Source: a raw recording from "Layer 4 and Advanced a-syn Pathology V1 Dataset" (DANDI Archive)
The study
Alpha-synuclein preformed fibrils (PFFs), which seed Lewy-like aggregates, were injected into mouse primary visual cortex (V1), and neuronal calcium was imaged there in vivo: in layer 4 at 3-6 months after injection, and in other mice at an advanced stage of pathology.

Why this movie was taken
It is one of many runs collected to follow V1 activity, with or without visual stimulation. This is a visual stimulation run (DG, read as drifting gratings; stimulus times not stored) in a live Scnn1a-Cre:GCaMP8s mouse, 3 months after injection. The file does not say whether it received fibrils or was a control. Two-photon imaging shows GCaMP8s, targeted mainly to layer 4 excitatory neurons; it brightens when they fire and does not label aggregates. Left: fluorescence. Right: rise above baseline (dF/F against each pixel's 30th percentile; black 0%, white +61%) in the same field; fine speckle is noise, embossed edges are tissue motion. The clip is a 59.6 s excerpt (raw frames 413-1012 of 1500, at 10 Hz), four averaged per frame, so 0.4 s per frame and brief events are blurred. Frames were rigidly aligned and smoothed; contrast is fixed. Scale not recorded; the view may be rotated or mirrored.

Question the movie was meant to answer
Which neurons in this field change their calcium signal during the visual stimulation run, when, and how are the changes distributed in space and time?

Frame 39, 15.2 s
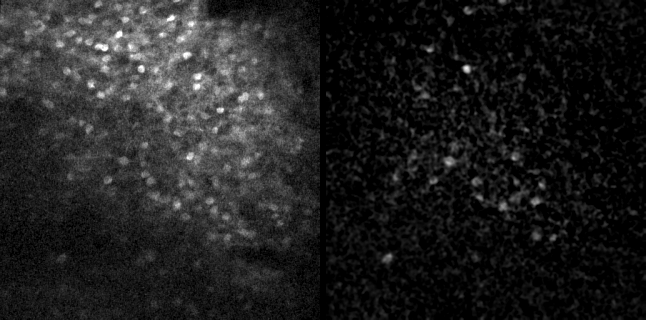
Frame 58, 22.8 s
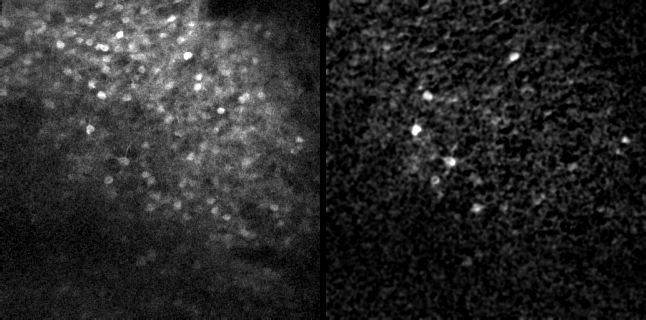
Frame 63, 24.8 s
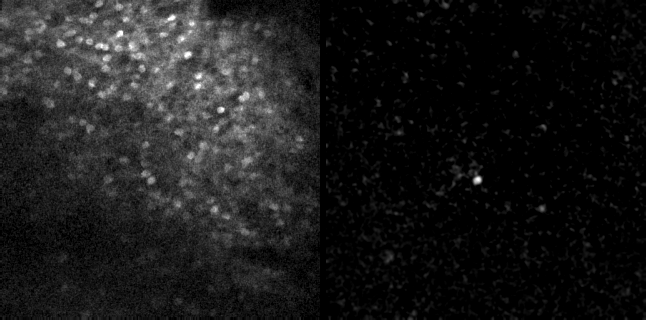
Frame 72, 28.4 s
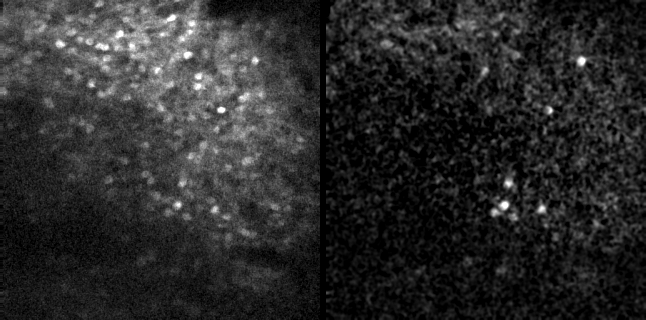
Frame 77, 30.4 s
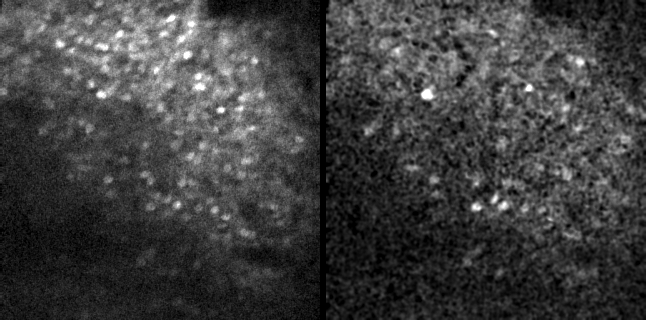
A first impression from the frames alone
A repeating order of firing along the margin, with its first two steps recurring about every 12 s. The notes treat these bouts separately, but they line up. The rhythmic margin neuron rises at 10.8, 22.8, 34.8 and 46.8 s. The border neuron follows about 1.6 s later, at 12.4, 24.4, 36.4 and 48.0-48.4 s. Lower-band or edge cells come next, at about 13.6, 27-28, 38.8 and 49.2 s. The individual rises are seen; the ordered sequence is inference. The delays are far too long for simple synaptic spread. If real, the order could reflect a grating set repeating every three cycles, cells tuned to different phases or periods of the trial, or a slowly moving cortical state. The third step varies in cells and delay, and the rhythmic neuron also fires in cycles without this sequence, so chance is a serious rival.

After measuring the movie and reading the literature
Apparent firing sequence is a shared stimulus clock
Two neurons in a mouse's visual cortex seemed to fire in a fixed order every 12 seconds, but the first follows a 4-second rhythm shared by all four visual-stimulation runs examined, the second fires only now and then in the gap after it, and a 12-second repeat this good turns up by chance in more than half of shuffled recordings.

Two limits come first. Stimulus times and grating identities are not stored, so the stimulus cause is inferred; and only 60 of 150 s was available. The decisive test that could be run went against the claim.

The first reader saw an order along the margin of the labelled band: a rhythmic neuron, a border neuron about 1.6 s later, then lower-edge cells, the first two recurring every 12 s. In neuropil-corrected traces both named cells peak when stated. The border events survive different neuropil weights and are not image motion.

The list leaves much out. The margin cell has a peak in each of 15 four-second cycles, though only 9 of 15 pass a strict event rule. The border cell also fires at 44 and 52 s and is silent at 0.4 s, so 4 of its 6 events fit. No lower-band cell of 33 rises in all four third-step windows, and 1 rises in three. Lower-band rises are more frequent in those windows (27, against 10-17 in shifted ones), which counts for the reader, but the windows were picked for it.

Four seconds is the key. It stands out in 4 of 4 grating runs and 0 of 2 spontaneous runs processed identically, so averaging did not create it. Counted from acquisition start, the field peaks at nearly the same phase in all four grating runs (P = 0.004, or 0.03 with one run per mouse). The 34 cells locked in both runs of this mouse agree to a median 0.1 s on that clock. That points to a triggered stimulus.

Given that clock, a lag is automatic: a cell active each cycle precedes anything firing in the trough. The margin-to-border correlation is matched by 29% of whole-cycle shifts and 10% of ordered pairs. For the 12 s spacing, 1 of 22 sufficiently active cells shows a four-event run, and shuffling cycles yields at least one in 57% of trials. The border cell alone gives p = 0.045-0.06, before selection. The relocated cell shows no such recurrence in the mouse's other grating run. Phase has no gradient across the field.

What may remain is one trough-phase neuron: its six events cluster in phase (p = 0.004, post hoc), but whole-trace locking is not significant and the other run does not confirm it. OFF-preferring neurons are known in mouse V1 (PMC9072422); grating-driven layer 4 cells are too (PMC7092962). Nothing firm is left as new.

The record reports none of this, and no source paper was found. Nothing can be tied to fibrils, since injection status is unknown.

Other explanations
1. Grating set repeating every three cycles (about 0.04). For: four border events 12 s apart; border period-3 p = 0.045 uncorrected. Against: selection-corrected P = 0.57, no population structure and cycle-lag-3 pattern correlation -0.06, extra events at 44 and 52 s, none at 0.4 s, no recurrence in DG01.
2. Border cell tuned to stimulus offset or late phase on some trials (about 0.4; compatible with the main explanation, and not a 12 s sequence). For: its six events cluster in phase, R = 0.95, p = 0.004, post hoc for 1 of 22 cells with enough events. Against: whole-trace locking not significant (p = 0.26 and 0.08), and DG01 has one clear event, unlocked (p = 0.34). Only 1 of the 60 locked cells lies more than 1.2 s from the field's phase, and it is another cell.
3. Slow cortical state moving along the margin (about 0.02). For: lower-band rises are more frequent in the third-step windows (27 against 10-17). Against: among 60 locked cells phase has no relation to x, y or diagonal (rho -0.01 to -0.03, p > 0.8); no lower cell rises in all four windows. A non-locked moving state was not separately tested.
4. Synaptic or fibril-related chain (about 0.01). Delay far too long for direct spread (established knowledge); injection status not stored.
5. Motion, focus or processing artefact (about 0.03). Motion: against; slow z-drift not fully excluded. The 4 s period equals exactly 10 display frames, but identically processed spontaneous movies lack it. Four-frame averaging could fold a fast rhythm to 4 s, but a 2 s harmonic and cell-shaped transients suggest real trial responses. Averaging blurs lags to 0.4 s; the 60 s excerpt leaves room for only five 12 s periods, which favours chance runs.

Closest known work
Nearest opened: PMC7092962 (passages). Two-photon drifting-grating imaging through layers 2/3 to 4 of mouse V1; responsive fraction rises with depth. Same: many stimulus-driven layer 4 cells. Differs: 6.5 s gratings, 13 s blanks, no order of firing in the passages read.
PMC9072422 (opened, passages): ON and OFF neurons mapped by calcium imaging in mouse V1. Same: a possible account of a trough-phase cell. Differs: flashed light/dark patches, not gratings.
PMC8643497 (opened, passages): fibril-seeded mice, awake two-photon imaging, somatosensory layer 2/3 at 9 months; more activity and synchrony. Same: disease model and method. Differs: area, layer, no gratings.
PMC5519560 (opening seen in search only): V1 neuropil modulated by moving gratings.
PMC8376248 (opening seen in search only): stable visual-cortex ensembles.
Left as new after these: nothing firm; only a possible trough-phase cell, n = 1.

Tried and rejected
Two- to seven-cycle trial structure in six movies: no population effect, few cells at p<.01 (0-4 per test).
Same trial order in the mouse's two grating runs: correlation 0.04 at matched index, no lag stands out.
Ordered pairs by event rule: 0 of 441, but the rule also missed the margin-border pair itself, because small margin peaks fail the threshold, so not counted as evidence.
12 s line in the global signal: present, but also in the spontaneous run.
Motion as cause of border events: rejected. Phase gradient across the field: none.
First statement that the third step is "a different cell each time" was too strong: cells partly recur, 8 of 33 in two or three windows.
A cross-run script failed and was rerun.

